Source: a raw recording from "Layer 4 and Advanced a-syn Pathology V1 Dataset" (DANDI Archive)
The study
Alpha-synuclein preformed fibrils (PFFs), which seed Lewy-like aggregates, were injected into mouse primary visual cortex (V1). Neuronal calcium was then imaged there in vivo, 3-6 months later in Scnn1a-Cre:GCaMP8s mice (layer 4) and 11-13 months later in Thy1-jRGECO1a mice (advanced pathology).

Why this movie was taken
It is one of many runs collected to follow V1 activity after injection; this one is a spontaneous activity run at 3 months in a live Scnn1a-Cre:GCaMP8s mouse. The file does not say whether the mouse got fibrils or was a control. Two-photon imaging of GCaMP8s, mainly in layer 4 excitatory neurons; it brightens when they fire and does not label aggregates. Left: fluorescence, fixed contrast. Right: same field, dF/F above each pixel's 30th percentile in this clip, 0% (black) to +107% (white); fine speckle is noise, embossed edges are tissue motion. The clip covers 59.6 s in 150 frames, 0.4 s apart, each averaging 4 raw frames (10 Hz; raw frames 1032-1631 of 3000), so fast events are blurred. Frames were rigidly aligned (largest shift 5 px), downsized and smoothed; bleaching was not corrected. Depth and scale are not recorded; the picture may be rotated or mirrored. The excerpt was not chosen for its content.

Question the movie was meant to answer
What spontaneous calcium activity, if any, occurs in this V1 field, where, and when?

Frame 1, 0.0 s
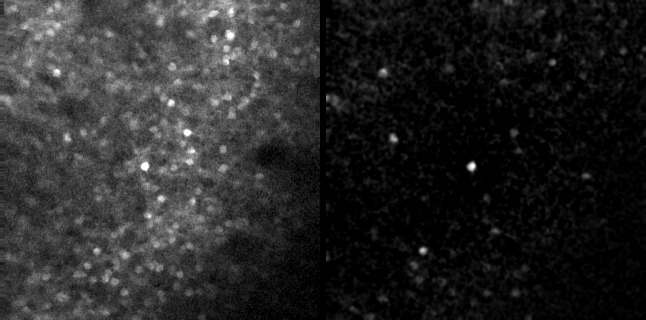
Layer 4 excitatory neurons of mouse V1 are the main population here: small, densely packed cells that receive thalamic visual input, excite one another and pass activity on to other layers, while local inhibition, unlabelled here, normally keeps their firing sparse. When a neuron spikes, calcium enters through voltage-gated channels and binds GCaMP8s, so its soma brightens within a fraction of a second and fades more slowly as calcium is cleared. Many somata stand out from a haze of labelled dendrites and axons; the dark patches are probably blood vessels or their shadows. With no stimulus in this run, firing should reflect ongoing thalamic and cortical drive and the animal's state. The wider study asks whether seeded alpha-synuclein alters such activity, but aggregates are unlabelled and this mouse's treatment is unknown.

At this moment the network is active but sparse. One soma near the centre is far above its own baseline, probably during or just after a burst of spikes, while three others are moderately raised and several weakly so. Their scatter among quiet neighbours argues against a population-wide event. Resting brightness alone does not mean firing: another very bright central soma shows only a faint rise, so it may simply hold more indicator or have a high baseline calcium.

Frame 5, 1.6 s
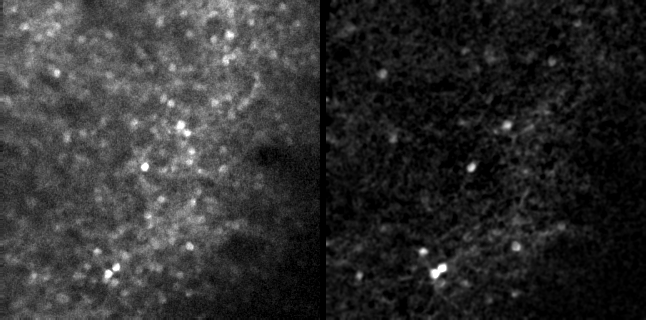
Individual neurons are taking turns: old calcium transients decay while other cells start firing. A soma high in the field flares by 0.4 s and then fades over about a second, as expected when calcium is cleared after a brief burst. The previously raised soma at lower left climbs to a peak at 0.8-1.2 s and then drops, while the central soma stays high and sags only slightly, so it has probably kept spiking.

At 1.6 s two touching somata near the lower-left cell brighten strongly within one 0.4 s step, another rises beside the very bright central cell, and the surrounding neuropil lifts weakly in a diagonal band. Near-synchronous neighbours plus neuropil suggest shared input or mutual excitation reaching dendrites and axons, perhaps the start of a wider event. However, several resting somata blur or dim at the same moment, so a small depth shift could contribute. Most neurons remain quiet.

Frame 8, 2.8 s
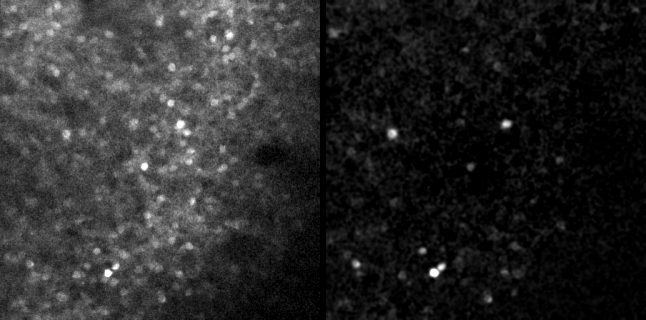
The wider event that seemed possible at 1.6 s did not develop; firing stays confined to scattered neurons with separate time courses. The diagonal neuropil lift fades by 2.8 s as resting somata become crisp again, so tissue motion, which also smears cells at 2.0 s, probably produced much of it.

The two touching lower-left neurons rise together but then part: one remains near the top of the range through 2.8 s, probably because it keeps spiking, while its partner begins to decline. Shared input may have started both, but their later firing or calcium clearance differs. The central soma's long transient now decays to a faint remnant, most steeply by 2.0 s, suggesting its burst has ended. The active soma to its upper right holds steady.

At 2.8 s a neuron farther left brightens sharply within one step. Refocusing may sharpen it, but its rise far exceeds that of its neighbours, so a fresh burst is likely.

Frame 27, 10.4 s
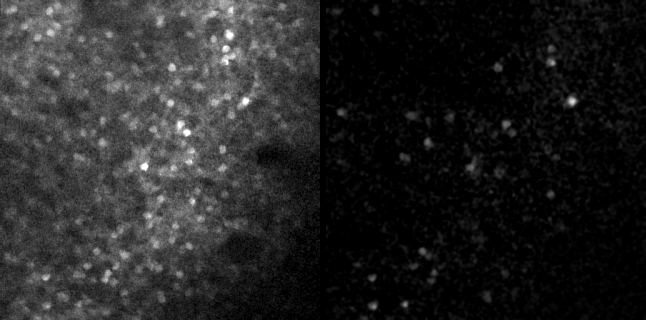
The network passes through a lull and then re-engages, with more neurons taking part but most of them more weakly. By 4.0 s the far-left neuron has lost nearly all of its transient, so its burst was brief. One of the touching lower-left pair instead declines slowly: it is still about 70% above baseline at 5.2 s, when almost every other soma and the neuropil are near baseline, so it probably keeps spiking through the lull.

By 6.4 s the neuropil lifts diffusely, mainly through the centre and right, while resting somata remain crisp. That favours shared input reaching many dendrites and axons, perhaps with a change in animal state, although a brightness change is not excluded. In mouse V1 layer 2/3, neuropil signals are coherent over at least 200 µm (PMC5519560), so a broad lift need not be an artefact. At 8.8 s two upper-right cluster cells and a lower-left cell jump within one 0.4 s step and fade over the next second, a short bout that points to common input to separated cells. By 10.4 s one neuron near that cluster, rising since 9.6 s, stands well above its neighbours, probably from a fresh burst.

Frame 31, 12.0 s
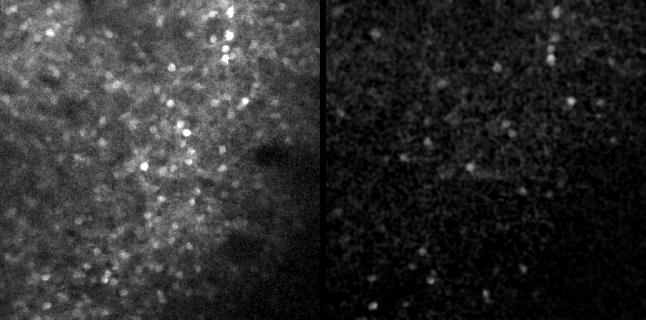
Scattered firing continues, and the active set shifts into the upper-right cluster. The neuron that flared at 10.4 s declines gradually but is still raised at 12.0 s. That is slower than the earlier one-second transient, so a few further spikes are probably topping up its calcium. Within the cluster, one soma strengthens by 11.2 s and climbs further at 12.0 s, while others are weakly raised or join by 12.0 s. This staggered recruitment fits shared input or local excitation, but does not prove that one cell drives the next. Several weak central-left rises fade by 11.2 s, whereas a soma at lower left stays raised throughout.

Faint at 11.6 s and clearer at 12.0 s, the neuropil lifts again, mostly in the upper two-thirds, probably as input reaches many dendrites and axons. Resting somata keep their sharpness, so a depth shift is unlikely to be the main cause. A thin streak extends sideways from the moderately raised central soma, lying along labelled processes there, and may be an active dendrite or axon, although a single frame cannot rule out a motion smear.

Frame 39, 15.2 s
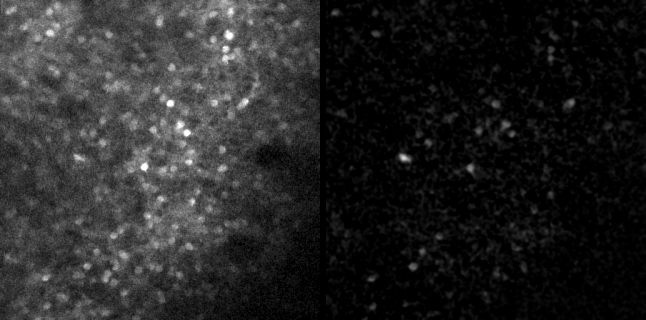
The network goes through a brief phase of shared activity in its upper and central parts, then quiets. The neuropil lift seen at 12.0 s falls by about half within 0.4 s, which a short volley of input could produce, because GCaMP8s signals can halve in about 0.2 s (measured in fly visual neurons, PMC10060165). A second lift, from 13.2 to 14.0 s, comes with more raised somata: the upper-right cluster stays up, a short chain of neurons above the centre appears, and a central neuron peaks at 13.6 s. At 13.2-13.6 s this lift is about twice as strong in the upper two-thirds as at the lower edge, and resting somata stay crisp, so common input probably reaches dendrites and cell bodies together.

By 15.2 s the neuropil and cluster are near baseline, consistent with firing falling and calcium being cleared. A top-left neuron flares at 13.6 s and is faint by 15.2 s. In contrast, a left-side neuron that began climbing at about 12 s stays strongly raised, probably because it keeps spiking while its neighbours fall quiet.

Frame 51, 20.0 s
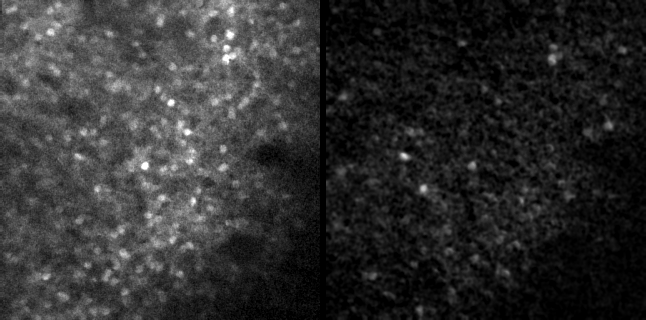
A few neurons keep firing while most of the network stays quiet, until a field-wide lift appears at the end. The left-side neuron stays strongly raised through 20.0 s, some eight seconds after it began climbing. Earlier transients here faded in about a second, so repeated spiking probably keeps renewing its calcium. It peaks at 16.8-18.4 s at nearly twice its baseline, probably its fastest firing so far, although its outline shifts slightly.

The central soma that was bursting at the start is again moderately raised through most of the interval, so the same neuron has returned to activity, while the other very bright central soma has fallen quiet. A neuron below and to the right of the left-side cell is recruited gradually, clear by 18.4 s and strongest at 20.0 s. An upper-right cluster cell flares at 17.2 s, weakens, then rises again at 19.6 s.

The neuropil begins to lift at 19.6 s and by 20.0 s is raised broadly, including the lower half, after near-silence at 19.2 s. Resting somata remain sharp through this rise, so widespread input or a state change is more likely than a depth shift, although a brightness change is not excluded.

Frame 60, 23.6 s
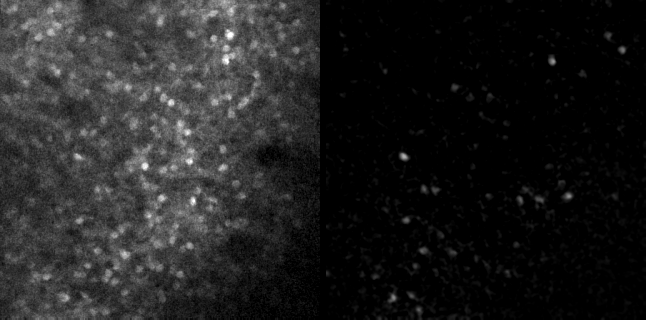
The field-wide lift gives way to a staggered succession of local bursts, mainly in the lower right-hand part of the network. A neuron there is rising by 20.4 s, near its peak by 20.8 s, and stays strongly raised until 22.8 s, too long for a single brief burst here, so it probably keeps spiking before fading. Several neighbours rise around 21.2-21.6 s, suggesting shared input or local excitation. A lower-left neuron peaks at 21.2-21.6 s and decays over the next two seconds, while the central soma that was active at the start of the clip loses its transient by 23.6 s. Activity then appears in upper-right cells and a bottom-left neuron.

The long-active left-side neuron weakens to near background by 22.8 s but brightens again at 23.2-23.6 s against a falling background, so fresh spikes are likely.

The diffuse signal drops across the whole field at 23.6 s, by about 9% in one step. Resting somata keep their outlines, so a depth shift is unlikely. GCaMP8s can halve in about 0.2 s (fly visual neurons, PMC10060165), so the network may simply fall quiet together, although a brightness change of the whole image is not excluded.

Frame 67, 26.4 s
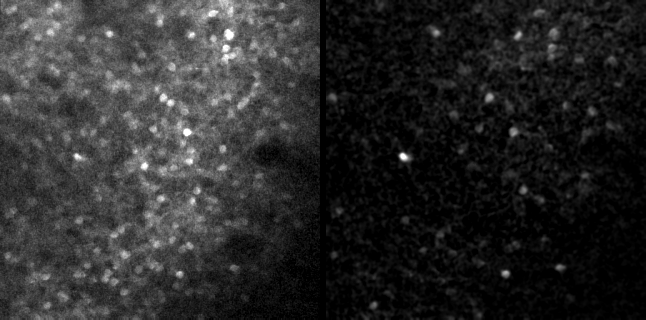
The network falls nearly silent and then re-engages, with one neuron firing through the change. By 24.0-24.8 s most somata and the neuropil are near baseline, yet the long-active left-side neuron stays raised and then climbs to its strongest level of this interval by 26.0-26.4 s. Its calcium is probably being renewed by further spikes, so its activity is not simply following the population.

Recruitment begins by 25.2 s in scattered cells, including a few at upper right and one near the lower edge that remains raised. The neuropil then lifts at 26.0 s and further at 26.4 s, mainly in the upper central and right-hand parts, as upper-right cluster cells and two neurons around the centre brighten. Individual somata starting before most of the diffuse signal fits shared input or local excitation building up. Resting somata stay sharp through the rise, so a depth shift is unlikely to explain the lift as a whole, although a small local one could still change how one or two cells look.

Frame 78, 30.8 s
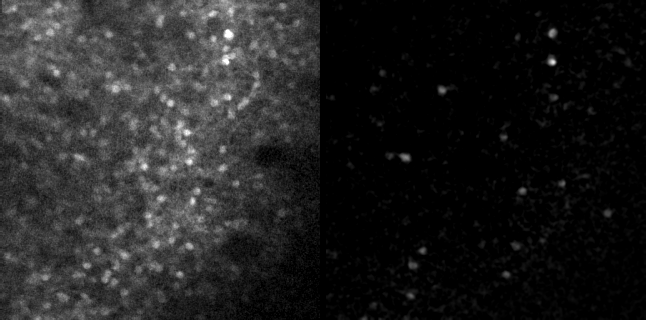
The population lift at 26.4 s was short-lived, and the network returns to sparse firing, with small groups of neurons taking turns. By 27.2 s the neuron above the centre has lost most of its transient, the very bright central soma has lost about half of its own, and the diffuse signal is receding. Such a quick fall fits a brief bout of firing followed by calcium clearance.

A weaker round follows at 28.8-29.2 s: an upper-left pair, an adjacent pair right of centre and a lower right-hand neuron are raised as the neuropil lifts modestly. Most resting cells remain crisp, so shared input is plausible, while the very bright central soma sits near its baseline and takes no part.

The left-side neuron stays high through 28.0 s and then fluctuates down to a moderate level by 30.8 s, probably because its spiking is slowing rather than stopping. At 30.4-30.8 s, an upper-right cluster neuron flares as the neuropil falls to its quietest level. Its rise against this falling background favours a local burst over a field-wide brightness change.

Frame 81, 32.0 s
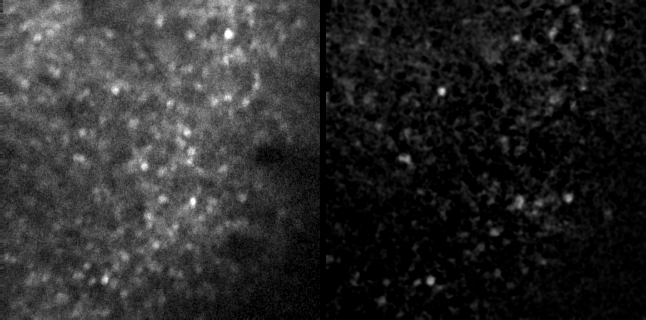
Sparse firing continues, but tissue movement obscures much of the apparent re-engagement. The upper-right neuron that flared at 30.8 s is already fading at 31.2 s, while its neighbours are still crisp, so its burst was probably brief and its calcium is being cleared. The left-side neuron stays moderately raised throughout, consistent with continued, slower spiking. A neuron above it dips slightly at 31.2 s, then strengthens to a compact peak at 32.0 s, probably from fresh spikes, although refocusing could add to this.

From 31.6 s the neuropil lifts, and by 32.0 s it is strongest in the upper half. Many resting somata blur or vanish at the same time, and the curved process at upper right loses continuity. A depth shift therefore probably explains much of the lift, although shared synaptic input could contribute. Neurons newly prominent right of centre and at lower left may have entered the plane rather than begun firing.

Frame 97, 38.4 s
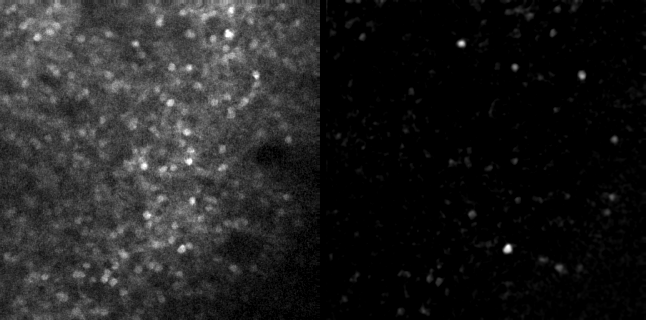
Firing passes to a new set of scattered neurons as the long-active left-side neuron finally falls quiet. It stays moderately raised through 34.4 s, is weaker by 35.2 s and is little above its surroundings by 36.4 s, so its spiking has probably stopped.

At upper right, the soma at the lower end of the curved process flares at 32.8-33.2 s, weakens, and rises again at 36.0 s. At 34.8 s the soma at its upper end and another to its left become strongly active together with a central neuron, a near-synchronous onset that suggests shared input. The first two hold through 36.4 s, then decline by 38.4 s, which fits repeated spiking followed by calcium clearance. More neurons join from 36.0 s, including one in the upper left, one below the centre and one beside the dark vessel-like area.

The lower-left signal survives moments of sharper focus at 32.4 and 33.6 s, so part of it may be real firing as well as plane shift. Motion smears cells again at 36.8-37.6 s. An upper neuron and a lower-central one burst during 37.6-38.0 s and stay raised at 38.4 s, while the diffuse signal falls across the field with somata crisp again, as expected if the rest of the network quietens.

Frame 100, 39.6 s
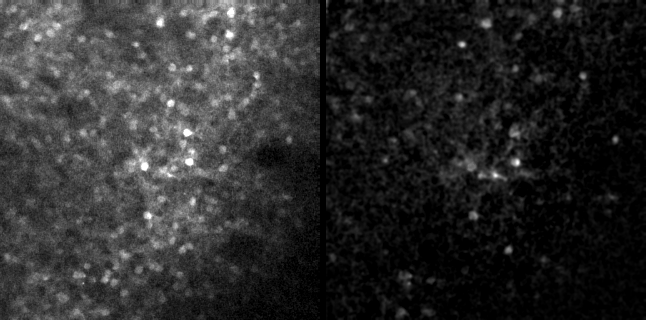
The network stays nearly silent through 39.2 s, then re-engages abruptly at 39.6 s, most strongly around and above the centre. Until then, older transients run down: the lower-central neuron that was high at 38.4 s fades steadily, as expected when spiking stops and calcium is cleared, and the soma at the upper end of the curved process weakens too. An upper neuron stays clearly raised throughout, so it probably keeps adding spikes.

One central soma is weakly raised by 39.2 s and bright at 39.6 s. This early start, with its outline still compact, favours real firing. Its neighbours and an upper neuron also brighten at 39.6 s as the neuropil lifts, so shared input is plausible.

The lift arrives in one 0.4 s step, but resting somata on both sides stay as crisp as before, and the rise is larger around the active central cells than at the lower edge. A depth shift is therefore unlikely to be the main cause. The thin streak near the centre also returns, as at 12.0 s; with cells in focus and active somata beside it, an active dendrite or axon is the more likely reading.

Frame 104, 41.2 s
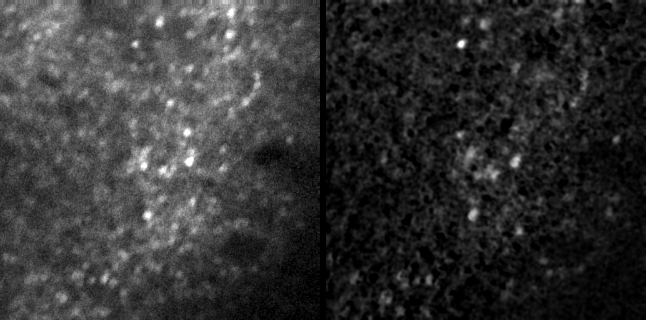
A local group of central neurons stays active for more than a second, which confirms real firing behind the re-engagement at 39.6 s. The central soma that started early peaks at 40.0 s and then declines only slowly, which suggests a burst followed by a few further spikes. A neuron below it climbs to a peak around 40.4 s and remains raised, and a diffuse patch to their left builds through 40.0-40.8 s. Their overlapping but unequal time courses fit shared input or local excitation, with the patch probably combining dendrites, axons and slightly out-of-focus somata. An upper neuron strengthens and stays high, while a top-right one flares at 40.0-40.4 s and fades.

The streak loses its thin shape by 40.4 s, yet its left part persists as a raised cluster that includes a small soma, so neurons there are probably firing too. At 40.8-41.2 s, however, the whole field lifts as somata blur and leave dark gaps, which points to a depth shift rather than wider recruitment.

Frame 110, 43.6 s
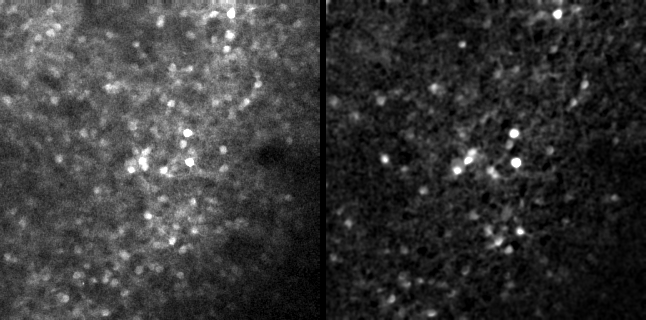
The network enters its strongest coordinated bout so far, as a scattered central group fires together for more than a second. One member of a tight diagonal trio strengthens from 41.6 s. By 42.0 s a soma to its upper right and one farther left are also high, and by 42.4 s the trio's lowest cell joins them and the central soma that led at 39.6 s returns to its peak. Several of these cells had been raised at 39.6-40.0 s, so the bout partly re-engages the same neurons. Refocusing at 42.0 s may sharpen this onset, but many equally crisp neighbours stay quiet, so real bursts are more likely. Most of these cells remain high through 43.6 s, suggesting sustained spiking, while the left one starts to decline.

A second, lower group follows, with one soma clearly raised by 42.8 s and stronger at 43.2 s, and a top-right neuron peaks at 43.6 s. This staggered recruitment fits shared input plus local excitation. Meanwhile the upper neuron and the soma below the trio fade.

Thin processes near the trio and the central streak appear at 43.2 s while somata are crisp, which again suggests active dendrites or axons, though a small plane shift remains possible.

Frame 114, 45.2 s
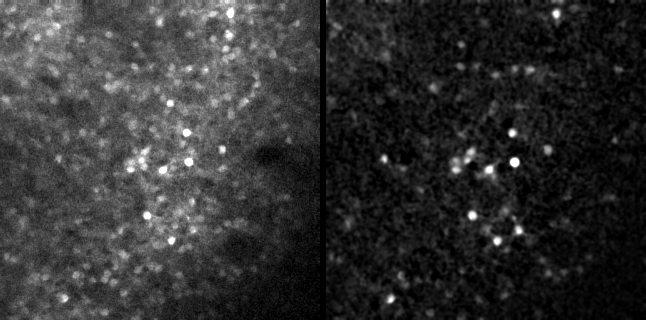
The coordinated bout outlasts its first participants: early members wind down while neighbours take over, so the active group keeps going by changing its membership. Of the two central somata to the right of the diagonal trio, the lower stays near the top of the range and the upper weakens only by 45.2 s, consistent with continued spiking. The trio stays high to 44.4 s and declines from 44.8 s, as expected when firing slows and calcium is cleared.

Meanwhile a soma between the trio and this pair climbs to a strong level by 44.4 s and holds. In the lower group, one soma strengthens at 44.4 s and another rises gradually through 45.2 s, and a bottom-left neuron far from the group also builds to a strong level by 44.8 s. These staggered rises again fit shared input or local excitation. The surrounding signal is lower by 45.2 s and the streak fades, while these somata stay high, which favours real bursts over a field-wide change.

A weak row of upper somata appears at 44.4 s as cells along the curved process dim, so a plane shift may explain part of that recruitment.

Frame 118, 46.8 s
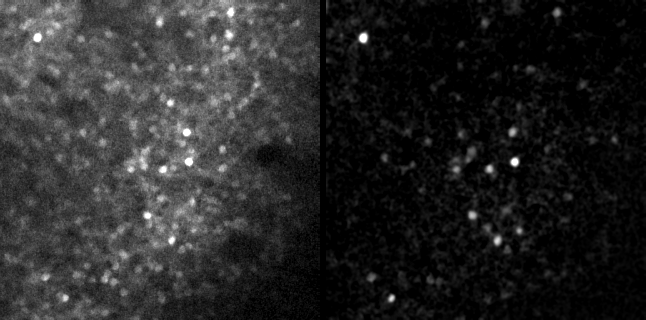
The coordinated bout winds down as its members stop firing at different times, while neurons far from the group burst on their own. The diagonal trio sinks to between a third and a half of its peak by 46.8 s. The soma beside it holds to 46.4 s, and the slow-rising lower cell below the trio to about 46.0 s, before both decline, as expected when spiking slows and calcium is cleared. The lower of the central pair remains near the top of the range throughout, so it is probably still adding spikes as its neighbours quieten.

The bottom-left neuron that has been building peaks at 46.0 s and then fades. The top-left neuron is weakly raised at 46.0 s, bright at 46.4 s and still high at 46.8 s. Motion softens other cells at 46.4 s, but this soma stays compact and bright once they sharpen, so a real burst is likely. Its distance and late onset suggest input separate from the central group's.

The diffuse signal falls across the field at 46.8 s as cells refocus, so part of that drop follows the small shift at 46.4 s and may slightly exaggerate the final decline.

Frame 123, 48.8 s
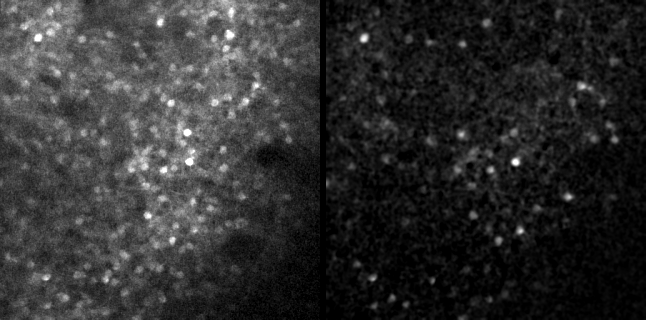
The central bout subsides to a lower level while weaker activity builds at its edges. The upper member of the central pair and the soma between it and the trio level off at about half their peaks, consistent with slower continuing spiking. Their lower partner stays near the top of the range through 48.8 s, more than six seconds after it returned to that level at 42.4 s, so repeated spiking is probably still renewing its calcium. The top-left neuron sags until 48.4 s and then starts to strengthen again, so it has probably fired afresh, while the bottom-left one has lost more than half of its transient by 47.6 s.

In the lower group, the soma that led its recruitment at 42.8 s, having faded by 47.2 s, revives by 48.4 s, while its neighbour slowly weakens. A soma farther right also climbs from 47.2 s and holds. The second soma along the curved process, just below its upper end, brightens at 48.4-48.8 s as the neuropil lifts from 47.6 s, most strongly on the right. Shared input could link them, but several cells along that process also become more distinct, so a small depth shift may contribute.

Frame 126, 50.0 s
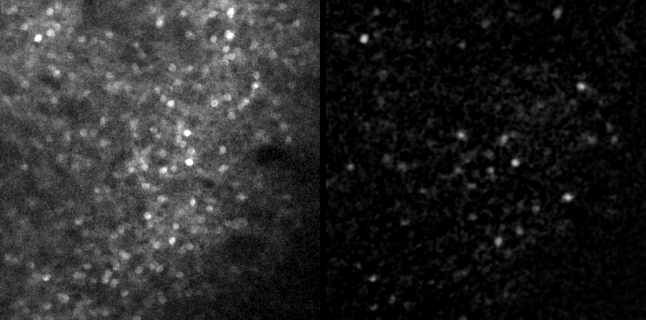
The central bout nears its end as its last strongly active member finally slows. The lower of the central pair is near the top of the range until 49.2 s, then falls by about a fifth by 49.6-50.0 s, which fits fewer spikes and calcium clearance. In contrast, the top-left neuron, which strengthens again to 49.2 s, the soma farther right and the second soma along the curved process remain clearly raised, so these well-separated cells are probably still adding spikes.

Firing also shifts between neighbours. A small neuron touching the very bright central soma rises from 49.2 to 49.6 s and is still above it at 50.0 s as that soma loses its weak transient. In the lower group, the soma that had revived at 48.4 s fades while its neighbour stays raised.

The diffuse lift persists to 49.6 s, when motion textures the field, then drops by about 8% in one step, most strongly away from the lower edge. Cells are crisp at 50.0 s, so a fall in network input is plausible, but some refocusing or a brightness change may make the quiet look deeper than it is.

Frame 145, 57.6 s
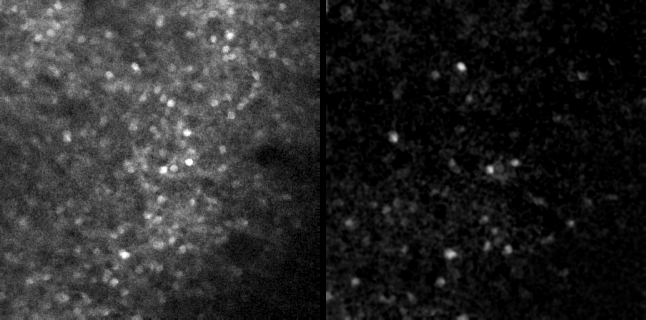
The network sinks toward silence and then re-engages with a different set of neurons, mostly on the left and lower left. The central bout has not revived by 52.4 s, beyond a modest rise in two of its members. The top-left neuron stays raised or is renewed until 52.4 s. Along the curved process, activity passes from the second soma, raised until about 51.6 s, to its neighbour at the upper end, which peaks at 52.0 s. All fade by 55.2 s, as expected when firing slows and calcium is cleared.

An upper neuron is recruited by 52.4 s and stays mostly near the top of the range through 55.2 s, probably spiking repeatedly while the rest quieten. The diffuse signal thins meanwhile, mainly in the upper half.

At 55.6 s several lower-left somata light up within one step, and more scattered cells are raised by 56.4 s, which could reflect shared input. Several look smeared and are lost by 57.6 s, and cells sharpen as the round starts, so a depth shift probably contributes. The lower-left soma that stays raised, a left-side one that builds to 56.8 s and holds, and a central one that strengthens are better candidates for real bursts.

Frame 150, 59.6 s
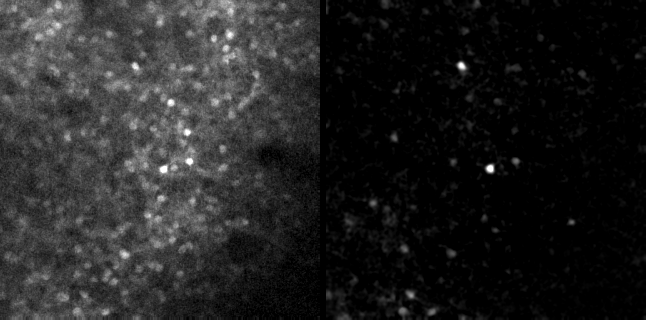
The network ends the clip as it mostly behaved throughout, with a few neurons firing strongly while most stay quiet. The central soma that was strengthening at 57.6 s climbs to near the top of the range by 58.8 s and holds it, even as the diffuse signal around it falls, so a real burst followed by continued spiking is likely. The upper neuron also stays high, probably because repeated spikes keep renewing its calcium.

The lower-left soma drops most by 58.0 s and the left-side one fades more slowly, consistent with bursts ending and calcium being cleared. Several smaller lower-left signals are lost by 58.4 s, so the wider recruitment of 55.6-56.4 s was brief, or partly a depth shift. By 59.6 s a few somata at the lower edge rise weakly, perhaps the start of another local round.

These neurons show no sustained population-wide synchrony in this clip, but with treatment unknown, that cannot be linked to alpha-synuclein.

